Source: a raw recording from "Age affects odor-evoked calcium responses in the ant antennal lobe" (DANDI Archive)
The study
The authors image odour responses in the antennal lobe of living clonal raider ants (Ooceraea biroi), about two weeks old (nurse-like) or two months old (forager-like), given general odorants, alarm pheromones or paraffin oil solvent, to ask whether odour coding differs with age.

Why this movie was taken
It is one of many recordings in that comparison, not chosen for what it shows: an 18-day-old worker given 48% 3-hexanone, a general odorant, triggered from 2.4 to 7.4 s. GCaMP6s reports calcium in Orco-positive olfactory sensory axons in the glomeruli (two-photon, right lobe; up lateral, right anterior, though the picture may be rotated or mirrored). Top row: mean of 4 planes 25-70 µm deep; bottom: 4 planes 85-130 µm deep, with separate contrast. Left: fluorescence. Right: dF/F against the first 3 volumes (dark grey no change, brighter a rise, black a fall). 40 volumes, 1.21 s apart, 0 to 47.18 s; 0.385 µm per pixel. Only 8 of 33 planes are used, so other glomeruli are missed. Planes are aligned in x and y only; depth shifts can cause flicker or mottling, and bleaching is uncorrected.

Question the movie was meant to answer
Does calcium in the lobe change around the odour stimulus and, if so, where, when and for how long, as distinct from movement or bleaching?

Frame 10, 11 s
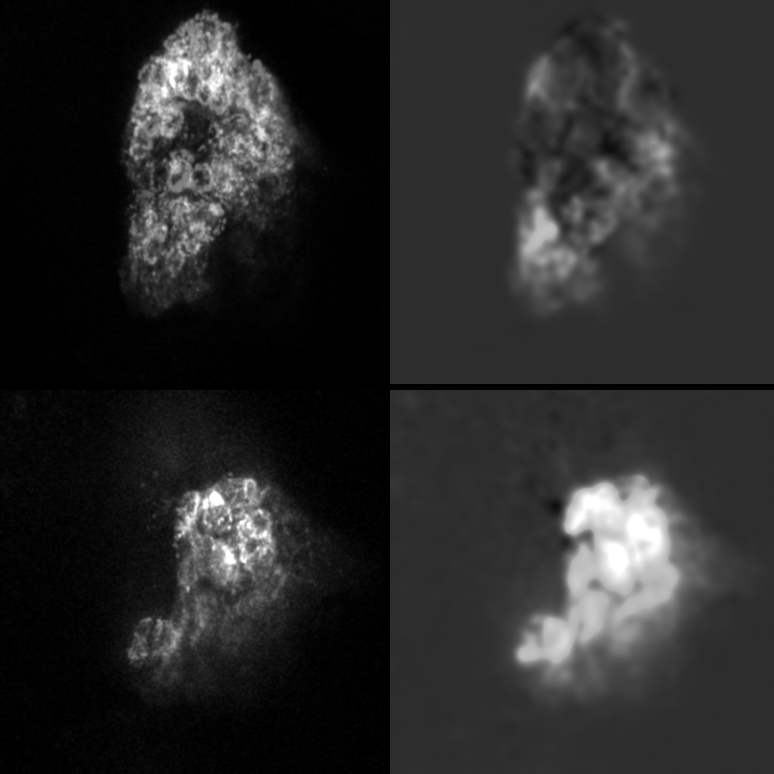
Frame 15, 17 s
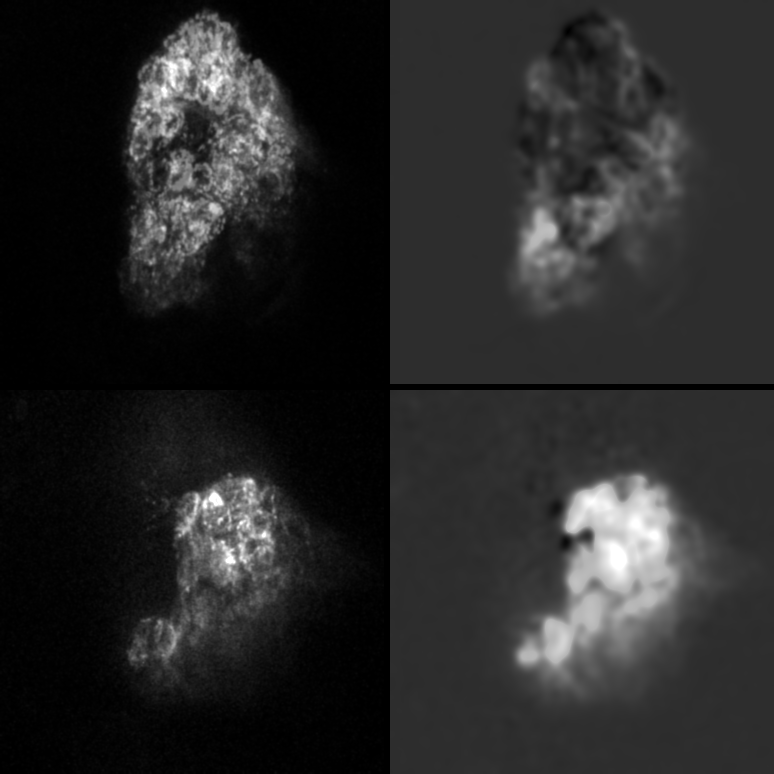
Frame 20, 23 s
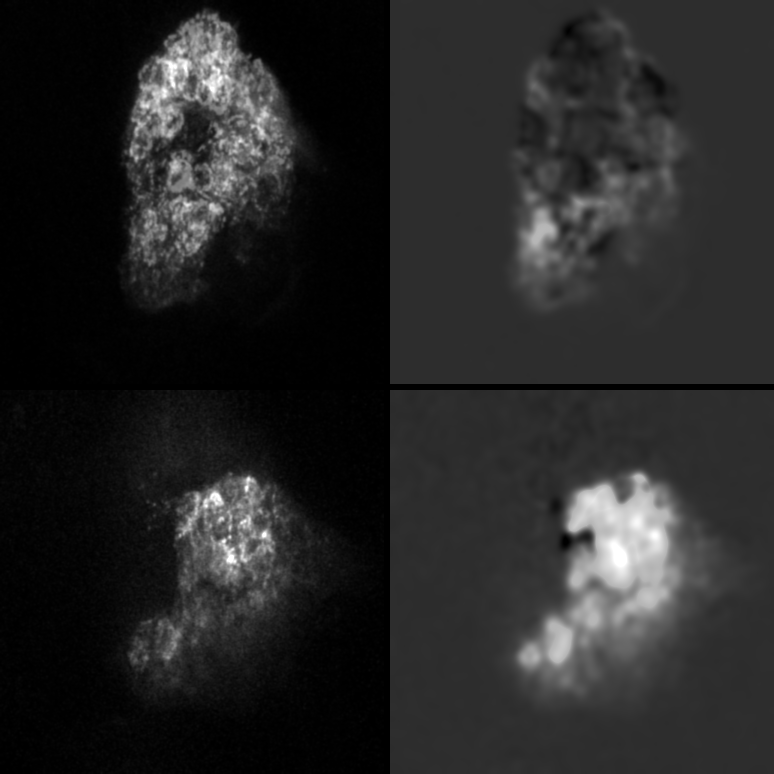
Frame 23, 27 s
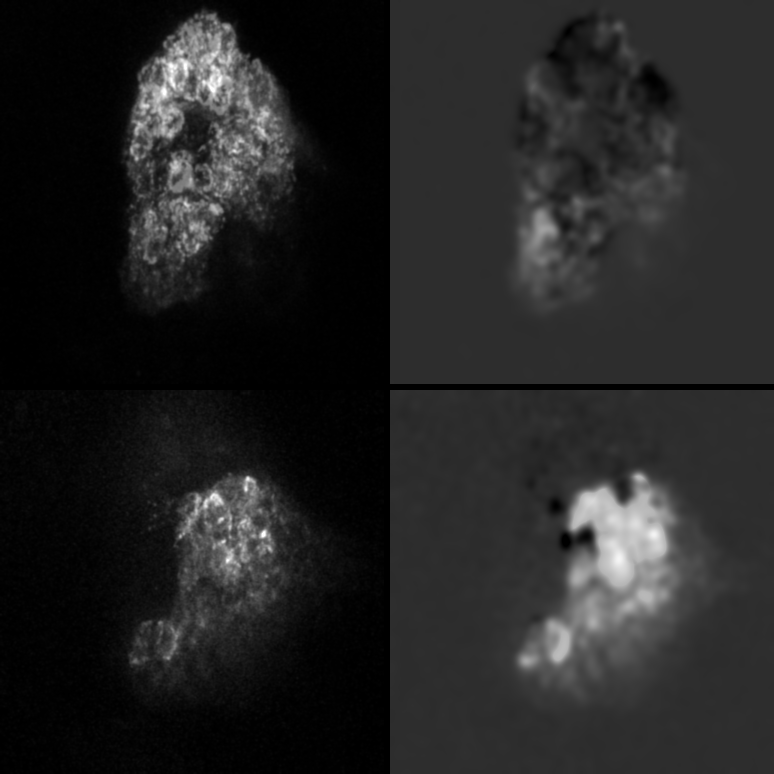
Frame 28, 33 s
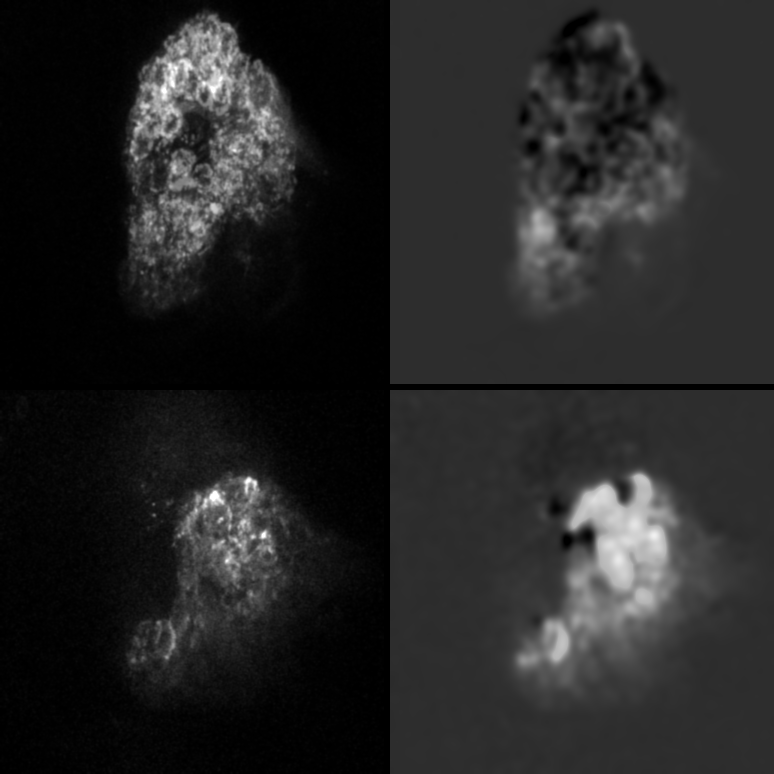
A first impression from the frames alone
Terminal calcium keeps rising after the valve shuts, holds a plateau for several seconds and is still raised almost 40 s later. The frames show the deep dF/F still growing at 8 s, after the nominal end of the trigger at 7.4 s. It stays near maximum to about 16 s and is still clearly raised at 47 s. GCaMP6s decay alone is usually a few seconds, so the sensor is unlikely to explain the whole tail. Candidates are 48% ketone lingering in the tubing or on the antenna, sustained receptor firing, or slow presynaptic calcium clearance. The near-parallel fall of strong and weak deep glomeruli does not obviously match a slowly falling odour concentration, which should usually release weak or low-affinity glomeruli first. A cause shared by the terminals is therefore worth testing. Map saturation and depth drift make the exact kinetics uncertain.

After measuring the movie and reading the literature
Ant smell-nerve calcium long outlasts a strong odour
In four of four recordings from three young ants, calcium in smell-nerve endings peaked after a five-second puff of strong 3-hexanone and was still raised about 40 seconds later, but these data cannot tell lingering odour from slow recovery of the nerve endings.

The missing test comes first: odour at the antenna was not measured, so the cause of this tail is untested. What is seen is solid. In this ant, deep sensory-terminal calcium stood at about 75% of its peak at 7.4 s, peaked at 14.5 s and kept 31% of peak in the last five volumes. Of 21 deep spots, 20 peaked after 8.4 s and 19 ended above +20%, but only 9 rose by more than 10% after 8.4 s. 'Plateau' describes this movie better than 'keeps rising'.

It repeats in 4 of 4 3-hexanone trials from three young ants, with 91 of 96 deep spots still raised at the end. Paraffin oil in the same ant and 3% ethanol in an old ant stay within +9% and end dimmer than they began. Plane averaging and excerpting cannot produce that difference, though they can make separate glomeruli look alike. Depth drift is present: paraffin alone gives a similar normalised late pattern, so only the amplitude of the tail, not its fine shape, counts against drift. Sensor decay alone should be nearly gone by 28 s (model).

The reader took the near-parallel fall as evidence against fading odour. The results are mixed. Weaker spots leave earlier or keep less in three of eight movie-by-depth sets, but in the main movie after bleach scaling they keep more, and late risers fall late in three movies. Treating the fall as pure clearance, two trials need odour drive well past 9.7 s (33% and 46% of the total), while this movie and one other need little (11-16%). Two trials of the same ant differ in speed of rise. I infer, at about 50%, that strong ketone building up and clearing slowly is the main cause, with slow terminal clearance (25%) and sustained firing (20%) as serious rivals.

The source paper already works with this time course: its peak window is about 10-16 s and its area runs to frame 40. By its caption Figure 4 plots 3-hexanone traces in six glomeruli, and the text notes a slower decline in one glomerulus of old ants. Odour responses that outlast the stimulus are known in fly sensory axons and, for several seconds, in ant projection neurons. What remains is a count of how widespread the tail is in these four trials, and a caution that decay differences in this dataset need a delivery control. Interest is low. The claim covers young ants and 48% 3-hexanone only.

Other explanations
(1) Slow presynaptic calcium clearance, or sensor buffering or saturation, about 25% as dominant cause. For: main movie and one other trial fit a brief stimulus plus a long fall; near-parallel deep falls; late-on, late-off order. Against: two trials need drive well after 9.7 s; raw tau is not longer in the 3.4 times larger same-ant trial (22.6 against 26.7 s), though after scaling the taus are 30 and 55 s and too loose to compare. 
(2) Sustained receptor firing after the odour leaves the air, about 20%. For: prolonged ORN axon responses are known in flies; the source paper cites possible gap-junction coupling of ant sensory neurons. Against: no spike data; cannot be separated from ketone held in the lymph. 
(3) Sensor decay alone, under 3%: a 5 s box with tau 1.5-5 s leaves at most 2% at 28 s and 0.1% at 45 s (model). 
(4) Drift, haze or display as whole cause, under 3%: paraffin and ethanol controls stay within +9%, but drift contributes to fine late pattern. 
(5) Bleaching: wrong sign.

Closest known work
Nearest opened: PMC11265976 (opened in parts): same data; plots 3-hexanone time courses in six glomeruli and notes a slower decline in one glomerulus of old ants. Left as new: only a count of the tail over many glomeruli in these 4 trials. 
PMC5960692 (opened, passages): Drosophila ORN axon terminals, 10 s odours, PID-checked pulses with suction; a median of 44% of ORN responses fall in one of its on, off and prolonged classes (I read the order as off or prolonged but the passage shown was cut, so I do not assign it); most positive responses fell rapidly and reached baseline within the 20 s recording. Same: axon calcium can outlast odour. Differs: lower doses, checked odour offset, much shorter tail, GCaMP1.3. 
PMC2841603 (opened, passages): Camponotus projection neurons, 1 s odours, some peaks after offset and return over several seconds. Same kind, but second-order neurons and shorter. 
PMC3499765 (opened, passages): OSN kinetics depend on receptor type and dose; no 40 s tail found. 
PMC9925048 (not opened; abstract in search): locust ORNs show several temporal response motifs. 
PMC10334690, an id tried from memory for the group's earlier imaging paper, was not available.

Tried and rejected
Timing from dF/F maps rejected (compressed and clipped). High-pass projection and map correlation were first taken as evidence against drift; paraffin gives similar normalised values, so they are withdrawn as tests and only the amplitudes are kept. Statement that onset is variable withdrawn: first rise is at the same volume in all four; only the rise speed varies. Statement that the fall is constant between trials withdrawn: raw tau 19-27 s, scaled 26-55 s. Peak-against-duration order as a test of lingering odour is mixed in sign. The bleach scaling borrows one paraffin trial and may include drift. Averaging 4 planes and keeping 8 of 33 cannot create the mean rise, but can mix glomeruli, make falls look parallel and hide depth drift; single planes were not available. Searches for super-sustained responses and delivery kinetics gave no direct match.

